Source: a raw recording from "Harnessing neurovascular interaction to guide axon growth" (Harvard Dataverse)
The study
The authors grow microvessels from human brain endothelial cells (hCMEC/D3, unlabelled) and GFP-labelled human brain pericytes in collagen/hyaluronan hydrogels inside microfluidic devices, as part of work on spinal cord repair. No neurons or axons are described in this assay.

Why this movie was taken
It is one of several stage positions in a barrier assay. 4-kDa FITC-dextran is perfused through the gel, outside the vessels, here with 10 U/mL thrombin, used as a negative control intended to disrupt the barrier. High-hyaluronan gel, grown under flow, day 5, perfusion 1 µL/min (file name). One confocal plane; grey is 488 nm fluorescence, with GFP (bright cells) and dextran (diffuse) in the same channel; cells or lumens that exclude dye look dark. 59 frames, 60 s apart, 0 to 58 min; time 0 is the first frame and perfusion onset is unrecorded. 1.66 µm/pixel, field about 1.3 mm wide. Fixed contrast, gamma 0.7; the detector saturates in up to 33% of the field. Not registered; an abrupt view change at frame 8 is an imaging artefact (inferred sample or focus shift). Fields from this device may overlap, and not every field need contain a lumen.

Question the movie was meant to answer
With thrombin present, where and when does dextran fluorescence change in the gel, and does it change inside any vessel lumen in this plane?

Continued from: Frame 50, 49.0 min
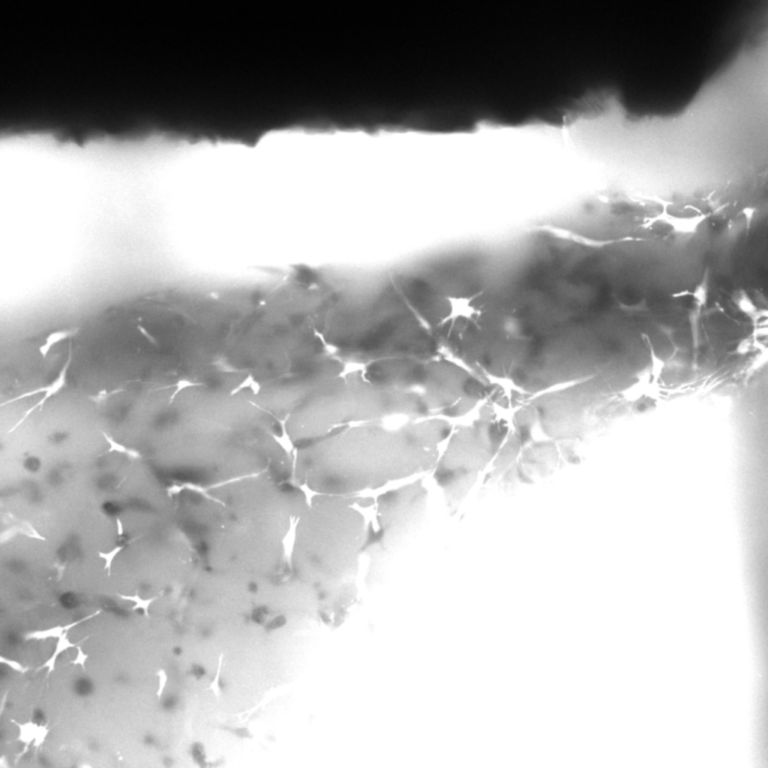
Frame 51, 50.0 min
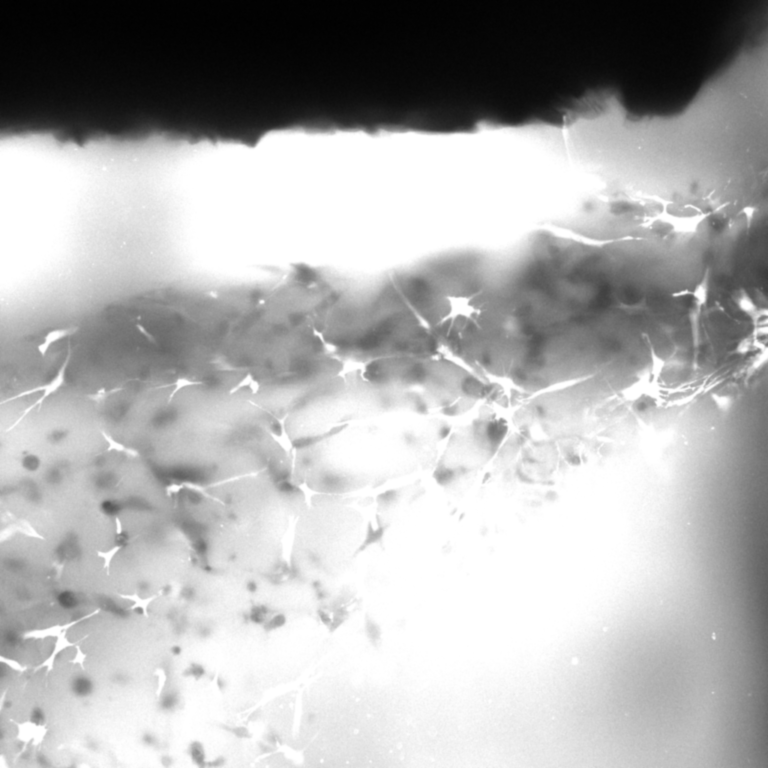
Dextran has now moved deeper into the gel as the pulse in the lower-right space passes. The outer and lower parts of that space drop out of saturation within a minute, leaving the strongest dye against the gel margin, while gel roughly 100-200 µm inward brightens. Diffusion could cover much of that distance, perhaps helped by fluid pushed into the gel. This resembles the change from 7 to 8 min. Most cells again hold position and focus, so both redistributions were probably at least partly real.

The upper strip loses some saturation on its left side while its bordering gel stays darker, again consistent with limited entry there.

Margin pericytes emerge from the glare still branched, so saturation had only masked them. The oval gel between pericyte processes in mid-band nearly saturates, but it was never dark and shows no endothelial wall. The rounded structure keeps its incomplete dark rim, and the left-central patch still excludes dye. No lumen leakage is demonstrated.

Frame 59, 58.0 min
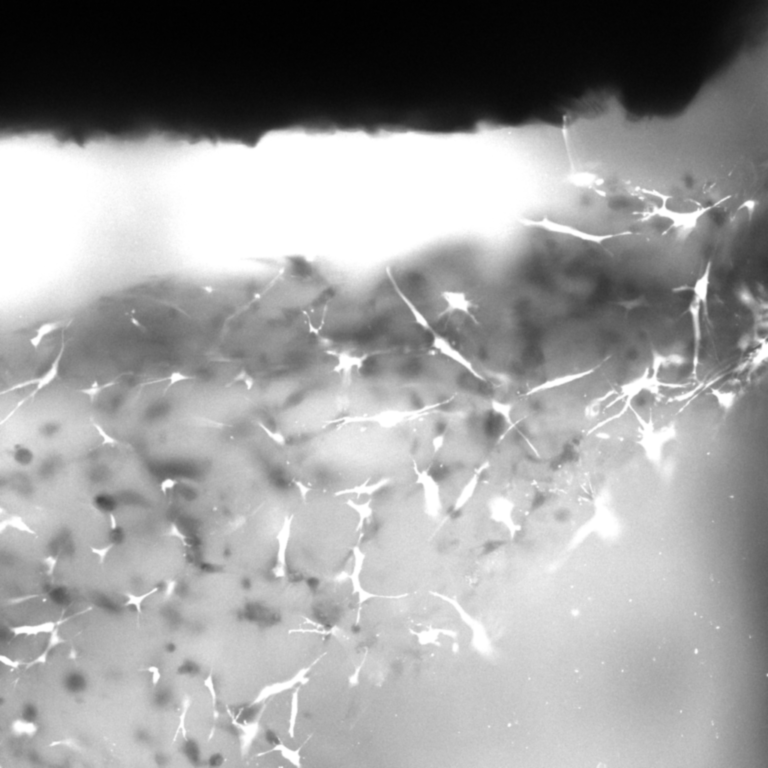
The dextran pulse settles rather than clearing. In the lower-right space, the part beside the gel loses signal mostly within the first minute and then slowly, while the outer part hardly changes. The adjoining gel dims more gradually, and by 58 min gel and space are nearly equal and both remain brighter than just before the pulse. The gel has probably lost some dye as well as out-of-plane glow while keeping a net gain. The oval mid-band gel fades gradually too, so it shows no sign of trapping dye as a sealed lumen might. The upper strip stays largely saturated and its bordering gel darker, consistent with restricted exchange.

Left and mid-band pericytes shift another 9-12 µm while the upper dye edge holds, and cells last sharp at about 11-12 min return to focus. Processes around the oval fade into separate segments, which could suggest retraction, but other pericytes sharpen nearby, so a change in depth is likelier than thrombin contraction.

The rounded structure loses its recognisable rim, weakening it as a lumen candidate. The left-central patch still excludes dye without a resolved wall. This field therefore ends without a lumen in which to test leakage.

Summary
Brain endothelial cells and pericytes share a gel that 4-kDa dextran and thrombin enter from outside. Tight vessels should exclude dextran; leaky ones should fill. At 0 min almost all signal is pericyte GFP. A faint haze reaches both pericyte-poor regions at 2 min, and at 7 min dye floods both, too fast for diffusion alone. By 8 min dye is clear among the cells, unlabelled cells, probably endothelial, appear as dark bodies, and the gel keeps filling until about 15 min. The lower-right space dims to a minimum at 16-20 min, refills slowly, receives a pulse at 49 min that reaches the gel by 50 min, then settles by 58 min above its earlier level. Three other fields of the same condition show the 2, 7 and 49 min steps in the same minutes, and one overlaps this field, so supply is uneven and flow-driven across the device. The upper strip accumulates dye, yet its bordering gel stays darker. The gel moves about 40 µm between 7 and 23 min and then reverses, bringing earlier cells back into focus in reverse order. Depth changes therefore explain most apparent retractions.

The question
Partly answered. The gel part is fairly clear: dextran is undetectable at 0 min, present among the cells by 8 min, still there at 31 and 48 min, and higher after the 49-50 min pulse (58 min). Exact rates are uncertain because of saturation, out-of-plane light and gel movement in depth; cells barely shift at 7-8 min, so a view change does not explain the arrival. The lumen part is not answered: no frame shows a lumen with a continuous wall. The round body at 8 min, the rounded structure at 47-48 min and the persistent left-central dark patch all fail that test. The movie therefore shows neither thrombin-induced leakage nor an intact barrier.

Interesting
1. Gel beside the upper strip brightens slowly but stays darker than deeper gel for 50 min despite saturating dye next to it. Dark patches there at 58 min suggest packed unlabelled cells, perhaps a lining; denser or thinner gel and depth differences are alternatives. A static high-hyaluronan gel without thrombin shows a similar darker zone between its bright space and the gel, so thrombin is not needed for it. Low to moderate confidence in restricted exchange, low in its cause. Test: z-stacks with VE-cadherin and ZO-1 staining, plus cell-free gels.

2. Pericytes show no clear contraction more than 50 min after dye arrives. Matrix adhesion or low thrombin sensitivity could explain this, but thrombin's arrival is unmeasured. A response need not change shape: in rat co-cultures, brain pericytes made endothelium leakier after 24 h of thrombin (PMC5425209). Moderate confidence in no gross response. Test: labelled thrombin, calcium imaging, phospho-myosin staining and a PAR1 agonist, with no-thrombin controls.

3. The gel starts moving faster just after the 7 min flood, then reverses, while the upper dye edge stays fixed and sharp. Late in the movie the left moves more than the right margin. Perfusion may strain this soft matrix and load its cells. Gel in the no-thrombin static movie also shifts and returns, so thrombin is probably not required. Fairly confident in deformation, unsure of cause: the 49 min pulse brought no comparable jump. Test: embedded beads, z-stacks and flow steps with pressure recording.

